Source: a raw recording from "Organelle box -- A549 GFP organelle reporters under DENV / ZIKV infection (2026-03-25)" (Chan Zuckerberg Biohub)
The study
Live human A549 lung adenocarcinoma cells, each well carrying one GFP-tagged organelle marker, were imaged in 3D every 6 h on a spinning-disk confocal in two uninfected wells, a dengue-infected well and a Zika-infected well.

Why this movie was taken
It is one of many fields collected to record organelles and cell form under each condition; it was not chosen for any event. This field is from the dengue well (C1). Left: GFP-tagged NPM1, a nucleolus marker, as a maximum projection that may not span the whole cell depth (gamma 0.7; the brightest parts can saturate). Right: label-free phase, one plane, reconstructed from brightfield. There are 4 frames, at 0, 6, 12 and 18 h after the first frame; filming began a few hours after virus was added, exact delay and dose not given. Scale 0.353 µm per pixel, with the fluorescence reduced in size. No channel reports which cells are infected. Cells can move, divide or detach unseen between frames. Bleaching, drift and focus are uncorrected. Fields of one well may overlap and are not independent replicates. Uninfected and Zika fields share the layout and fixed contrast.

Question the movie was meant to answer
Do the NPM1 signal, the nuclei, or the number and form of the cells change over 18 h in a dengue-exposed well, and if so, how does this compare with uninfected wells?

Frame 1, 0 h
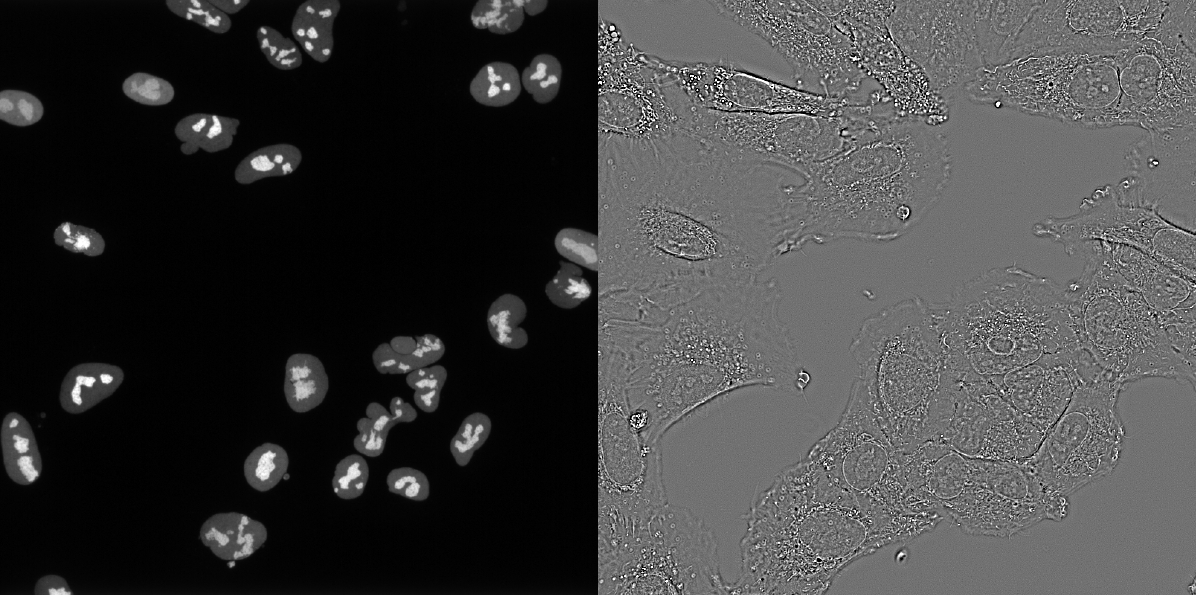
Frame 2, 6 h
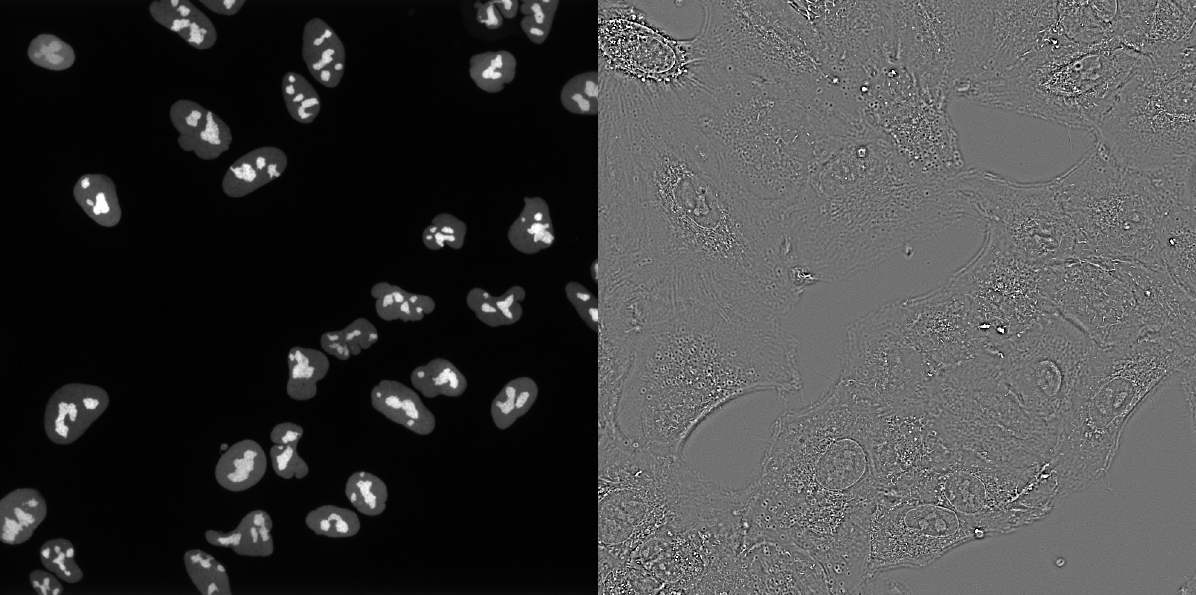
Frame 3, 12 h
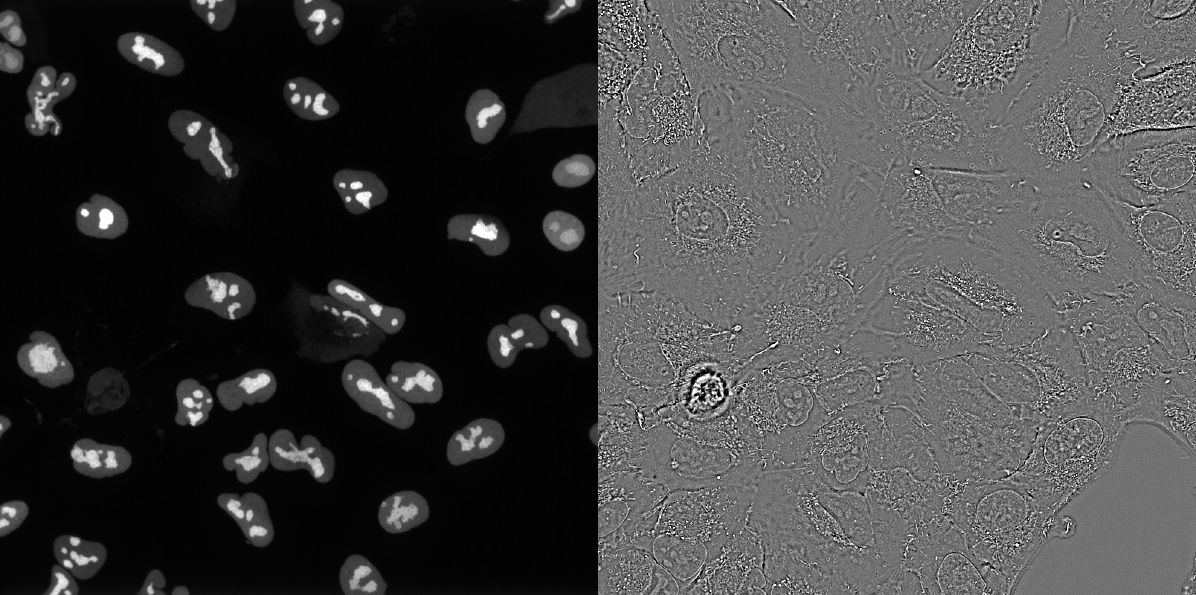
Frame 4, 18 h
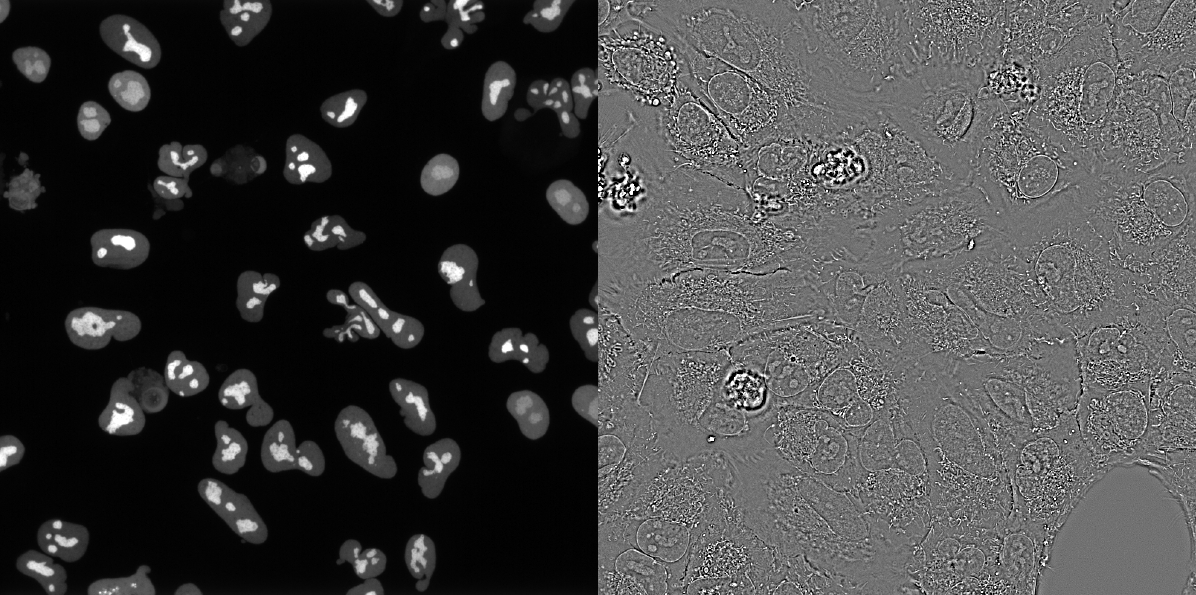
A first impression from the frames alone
Nucleus leaks NPM1 at 12 h, then is sealed but split into finger-like lobes with thread-like nucleoli at 18 h. The frames show faint NPM1 throughout the cytoplasm with bright nucleolar strands at 12 h. At 18 h the cytoplasm at the same place is dark, and a hand-shaped nucleus carries a thin nucleolus in several of its fingers. It is established that ruptured nuclei can reseal and re-import their proteins. It is inference that this is one cell and that rupture and resealing left a more deeply divided envelope, with nucleoli drawn out inside the lobes. Nucleoli usually round up under surface tension, so threads imply confinement, anchoring to chromatin or recent stretching. An alternative is abnormal mitotic exit, with NPM1 re-entering a poorly assembled nucleus.

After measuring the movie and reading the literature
Leaky nucleus, later a sealed many-fingered nucleus
In a dengue-exposed well, one lung-cancer cell had a nuclear protein spread through its cytoplasm at 12 h, and at 18 h the nucleus at that spot was no longer leaking and was deeply fingered; a nuclear rupture and repair in one cell fits best, but the cell was not followed between frames, an abnormal division is not excluded, and neither the rupture nor the virus is shown to have made the fingers.

The tests that would settle this could not be run: the cell was not followed between frames 6 h apart, and there is no DNA, lamin, NLS or virus signal. What follows is one site.

A nucleus that breaks in interphase loses soluble proteins, while NPM1 held in nucleoli stays longer. The 12 h frame looks like that. GFP fills one flat cell (median 4 units over near-zero background), its nucleoplasm is half as bright as the neighbour's, and a few long nucleoli stay bright. At 18 h the same neighbour lies beside a hand-shaped nucleus with no GFP outside it (-0.2, SD 0.2), the least solid of 445 detections (0.65, after a hand-placed cut). Nucleolar strands about 4 px (1.4 µm) wide run into several fingers. Projection cannot have made the cytoplasmic signal or its loss, given the neighbour's steady total; it could merge or overlap lobes in depth, and it makes totals unreliable.

Rupture and repair in one cell is the best reading, at about 60%. Against it, projected signal rose from 51,000 to 84,000, and the leaking nucleus was still about five times brighter than its cytoplasm, where full rupture brings levels close (PMC5527285).

Abnormal division is the main rival. A ring test on 562 nuclear detections flagged 25. All 6 flags in uninfected movies (145 detections) were paired or speckled post-mitotic cells, unlike the target. However, their cytoplasmic scores span the target's, and elsewhere in this field a mitotic cell at 12 h is replaced at 18 h by a many-lobed nucleus with a faint leak. That weakens the case for rupture.

Interphase-looking leaks were 3 of 120 detections in this movie, one of them that possibly post-mitotic nucleus, 1 of 113 in ZIKV_2, 0 of 103 and 0 of 81 in two further dengue fields, and 0 of 145 uninfected. This was judged by eye, in few wells, and shows no dengue effect. The full sequence was traceable in 0 of 5 other movies.

That rupture made the fingers is not supported. The outline is hidden at 12 h, strands already lie where fingers appear, the 6 h candidate is lobed, and lobed nuclei occur in uninfected wells. In published time-lapse, blebs usually precede rupture (PMC13761373) and curvature favours rupture (PMC8928808). The strands are thin but 42 detections were narrower; confinement in a narrow lobe would suffice.

The nearest opened work, PMC5527285, already shows rupture, repair and fragmentation in cancer cells, with rupture in A549. What remains new is one co-occurrence in a dengue-exposed well.

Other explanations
1) Abnormal mitotic exit between 6 and 12 h: about 20%. For: post-mitotic cells in uninfected movies have similar cytoplasmic signal (scores 2.1-9.7, target 5.1). In this field a mitotic cell at y104 x559 at 12 h is replaced at 18 h by a many-lobed nucleus with a faint leak at y97 x566 (same cell not proven). Against: the 6 post-mitotic flags in uninfected movies are paired, compact or speckled; the target is single, elongated, with few large nucleoli.
2) A different cell moved in: about 12%. For: rise in projected signal, no tracking. Against: same position flush with an unchanged neighbour, no corpse there.
3) Nuclear pore or NPM1 transport change by virus: about 4%. For: DENV and ZIKV alter nucleoporins (PMC7354628). Against: rare cells, full recovery at the site.
4) Dying cell at 12 h: about 3%. Against: flat and unblebbed in phase; dead cells here are round.
5) Artefact: about 1% for the leak; fingers may partly be lobes overlapping in depth.

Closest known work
Nearest: PMC5527285 (opened): excess actomyosin contractility causes interphase nuclear rupture, resealing (events averaging 15 min) and nuclear fragmentation in cancer cells; nuclear rupture also reported in A549. Same: rupture, recovery, misshapen nuclei. Differs: phosphatase knock-down, NLS reporter, no virus. Left as new: only the co-occurrence of an NPM1 leak and a later fingered nucleus with nucleolar strands in a dengue-exposed well, one site.
PMC13761373 (opened): over 80% of nuclear blebs precede rupture, 20% follow it; repair in 10-15 min; lobulation distinguished from blebs. Differs: mouse fibroblasts and HT1080, NLS-GFP, no virus.
PMC8928808 (opened): high curvature dilutes lamin B and favours rupture; A549 used. Differs: no virus or nucleolar strands.
PMC7354628 (opened): DENV and ZIKV alter nucleoporins and the envelope in Huh-7; cites kidney-shaped nuclei in ZIKV cells. Differs: fixed cells, no leak and recovery.
PMC10754076 (opened): perinuclear flavivirus compartments; no rupture in the passages read.
PMC7381349 (opened): ZIKV organelle changes; nothing matching in the passages read.
PMC8725468, PMC8657813 (abstracts only): envelope rupture and reform with deformation; ESCRT repair.

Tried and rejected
Low solidity (below 0.85) as a dengue effect: rejected; 9/93, 5/67 and 3/65 in DENV, 9/96 in ZIKV, 5/55 and 2/69 uninfected, with touching nuclei included.
Leak as a dengue effect: not established; 3 of 120, 0 of 103 and 0 of 81 in three fields of one dengue well, classified by eye and unblinded.
First leak screen picked up the bottom illumination edge in every movie; replaced by the ring test in a check, which excludes that edge but misses faint leaks and those near the bottom.
Mass balance: not valid in a clipped maximum projection.
Tests that could not be run: tracking between frames, 3D continuity of lobes, DNA, lamin or NLS signal, infection status.

